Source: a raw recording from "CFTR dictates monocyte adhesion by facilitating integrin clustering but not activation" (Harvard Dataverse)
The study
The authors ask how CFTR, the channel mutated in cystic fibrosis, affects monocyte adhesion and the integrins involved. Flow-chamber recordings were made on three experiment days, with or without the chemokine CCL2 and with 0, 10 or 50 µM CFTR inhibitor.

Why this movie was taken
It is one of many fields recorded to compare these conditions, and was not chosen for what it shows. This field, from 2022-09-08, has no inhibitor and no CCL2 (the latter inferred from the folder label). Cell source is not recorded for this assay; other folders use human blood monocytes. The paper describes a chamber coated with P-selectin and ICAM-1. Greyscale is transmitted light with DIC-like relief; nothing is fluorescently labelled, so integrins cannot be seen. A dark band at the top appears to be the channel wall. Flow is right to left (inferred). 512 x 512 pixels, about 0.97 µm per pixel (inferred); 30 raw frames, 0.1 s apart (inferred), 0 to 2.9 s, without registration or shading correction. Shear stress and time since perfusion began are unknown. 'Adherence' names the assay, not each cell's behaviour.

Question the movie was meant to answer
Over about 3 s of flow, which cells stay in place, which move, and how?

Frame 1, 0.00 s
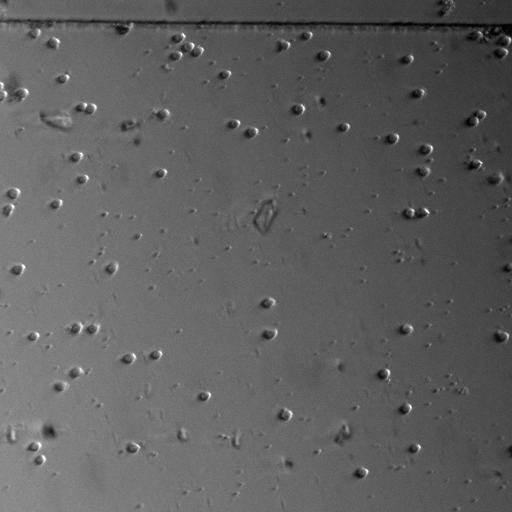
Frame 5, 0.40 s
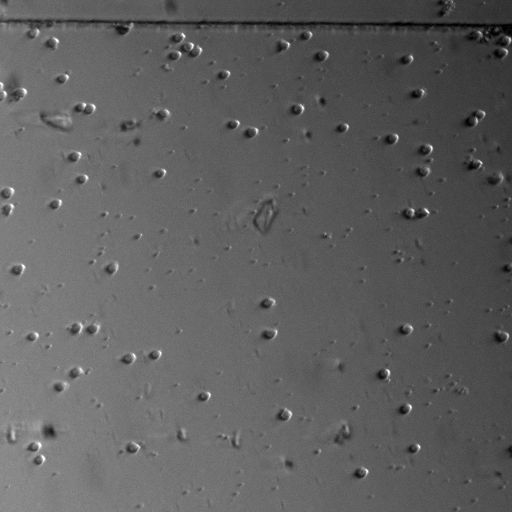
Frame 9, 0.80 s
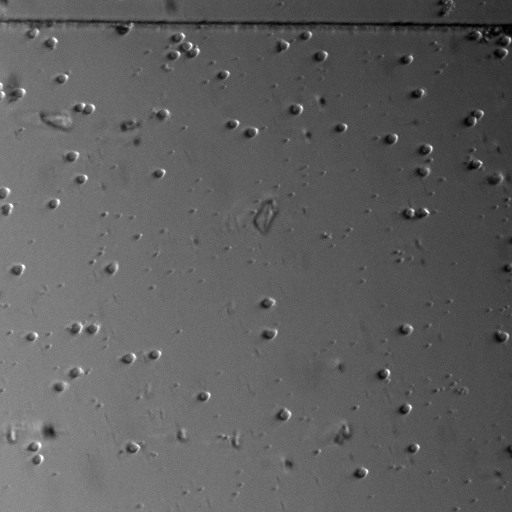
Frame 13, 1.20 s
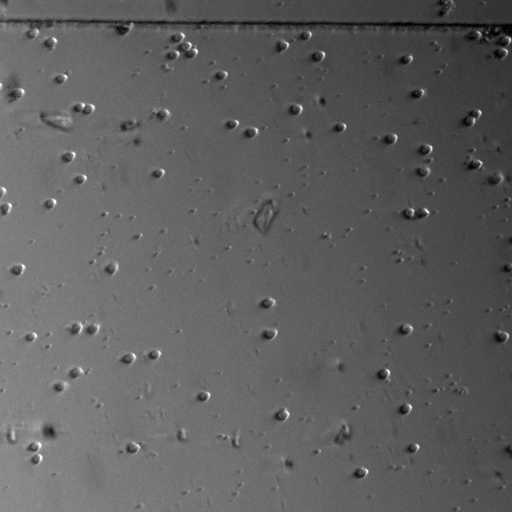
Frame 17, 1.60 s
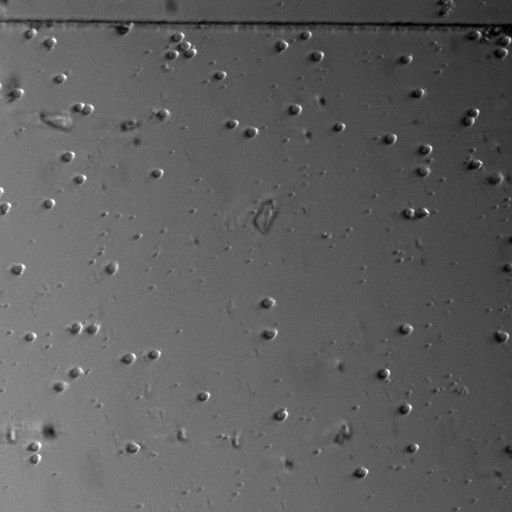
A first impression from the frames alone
Rolling cells and held cells occupy different parts of the same untreated field. Seen: most wall-side cells creep downstream by several µm over 2.9 s. Most cells farther away stay within about 1 µm, with exceptions on both sides. The shift from mostly rolling to mostly holding is fairly abrupt at the downstream end, where several rollers lie just wall-side of two cells that do not move. Known: shear usually falls close to a side wall, so stronger flow is an unlikely reason for more motion there. Inference: ligand density or the ICAM-1/P-selectin ratio may vary across the channel, or the cells farther out may have been in contact longer. If coating is the cause, where a field sits across the channel could change its apparent adhesion as much as a drug does.

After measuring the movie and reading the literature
Rolling cells crowd one side of this field
In this one field, 26 of 34 slowly rolling cells lie in the third of the channel nearest the visible wall, while the 28 cells that stay put show no clear preference; the cause is unknown and the pattern only partly repeats in other fields.

What cannot be settled comes first. Coating, arrival of flowing cells and time since contact were not measured, 3 s clips cannot supply them, and the source paper could not be opened. The cause is therefore untested.

What is seen is a strong bias in one field. Of 62 tracked cells, 29 of 39 within about 200 µm of the visible wall moved, against 5 of 23 beyond. It survives a cut chosen after looking, other thresholds and removal of touching cells. The frames are raw and consecutive, and held cells stay within a fraction of a pixel, so processing or drift did not make it. The claimed abruptness is not established, since the transition zone is nearly empty.

Counts refine the picture. By thirds of the channel, rollers are 26, 5 and 3 and held cells 8, 11 and 9. In this field it is the rollers that are localised; 28 held cells show no clear preference. That does not generalise: held cells are uneven in field 3 (20/19/5) and with CCL2 (45/17/18).

The pattern repeats weakly in vehicle fields 1 and 3 and fails in field 4, the 10 µM inhibitor field and the CCL2 field. One-sided roller crowding appears in three of five other movies; field 4 crowds both sides. Pooled vehicle fields do show less rolling away from the nearest wall, even without the main movie, but the inhibitor field rolls 25 of 28 at mid-channel.

My preferred account, about 40%, is uneven arrival or tethering plus longer residence near walls. All six movies have most of their counted cells in the top third (sums), and near-wall rollers are slower when pooled. Against it, the speed trend is significant singly in only two fields, is absent in field 1's thirds, and cannot produce the main-movie excess by itself (count times displacement 150/76/19). A coating gradient, about 25%, overlaps with it, because ligand also sets tethering. Longer contact of held cells is possible; only two of 60 cells changed state. Specks are not associated with holding. Near-wall movers are not faster, so the first reader's doubt about stronger near-wall flow is reasonable.

Position-dependent leukocyte adhesion is known: PMC6008471 maps sidewall against centre. What is left is a small, partly repeating case in this assay. It is a reason to compare fields at matched positions, not evidence that the drug comparison is biased.

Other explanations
1) Cross-channel coating differences, about 25%, untested (ligand not imaged). For: mid-third rolling fraction is lowest or joint-low in fields 1, 3 and 4 (4/24, 5/24, 3/5) and low in main (5/16); stratified vehicle test of rolling against nearest-wall distance p<0.0002, also without main; neighbours share state in main (0.66 vs 0.50, p=0.0005), field 3 (p=0.003) and CCL2 (p=0.006), not field 4 (p=0.77). Against: 10 µM field rolls 25/28 at mid-channel; CCL2 rolls more there (6/23) than at the top (3/48).
2) Longer contact of held cells, about 15%, untested. Few state changes (2 of 60 cells start moving, none stops) mean 3 s cannot decide it.
3) Unidentified, including mixed cell types and chance choice of field, about 20%.
Not supported: stronger shear near the wall (near-wall movers are if anything slower; shear itself not measured); specks holding cells (3.47 movers vs 3.19 held within 30 px, p=0.85; no field below p=0.07); drift, contacts or threshold. Left-right position in main is weak (21/33 vs 13/29 moving).

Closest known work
Nearest: PMC6008471 (opened in passages). Same: leukocyte adhesion mapped across microchannels, with sidewall and centre differing, shear highest at the centre, ICAM-1 contribution greatest there, slow rolling seen at sidewalls. Differs: expansion channels, effect driven by red cells, cells on the sidewall itself. Left as new: at most a split of rolling and held counts across the floor of a P-selectin/ICAM-1 channel, in a few fields. PMC2740820 (opened in passages): margination to sidewalls in shallow channels, whole blood. PMC3110418 (abstract only): patterned ligand steers rolling. PMC4928115 (opened in passages): rolling on P-selectin, no cross-channel map found. PMC5663538 (opened): no match to the position terms. PMC13685610 (passages): no position analysis found.

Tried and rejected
The first detector marked bright and dark lobes separately and gave about -0.7 px for held cells; template matching on the cell body brought this to ~0. My first draft called held cells evenly spread in general; field 3 and CCL2 contradict that, so it is withdrawn. It also called roller crowding top-sided in four of five other movies; field 4 is two-sided, so it is three.
Data handling: no projection or averaging; all 30 raw frames in order, unregistered. The excerpts could mislead in two ways: 3 s cannot separate very slow or paused rollers from held cells (far-side cells 59 and 65 moved -1.8 and -1.2 px, below threshold), and one field samples one place. Frame-edge cells were missed; cell 30 lost its track but moves by eye. Cells are spatially clustered and all fields share one day, so p values overstate the evidence. Mover/held contrast differs inconsistently between fields.

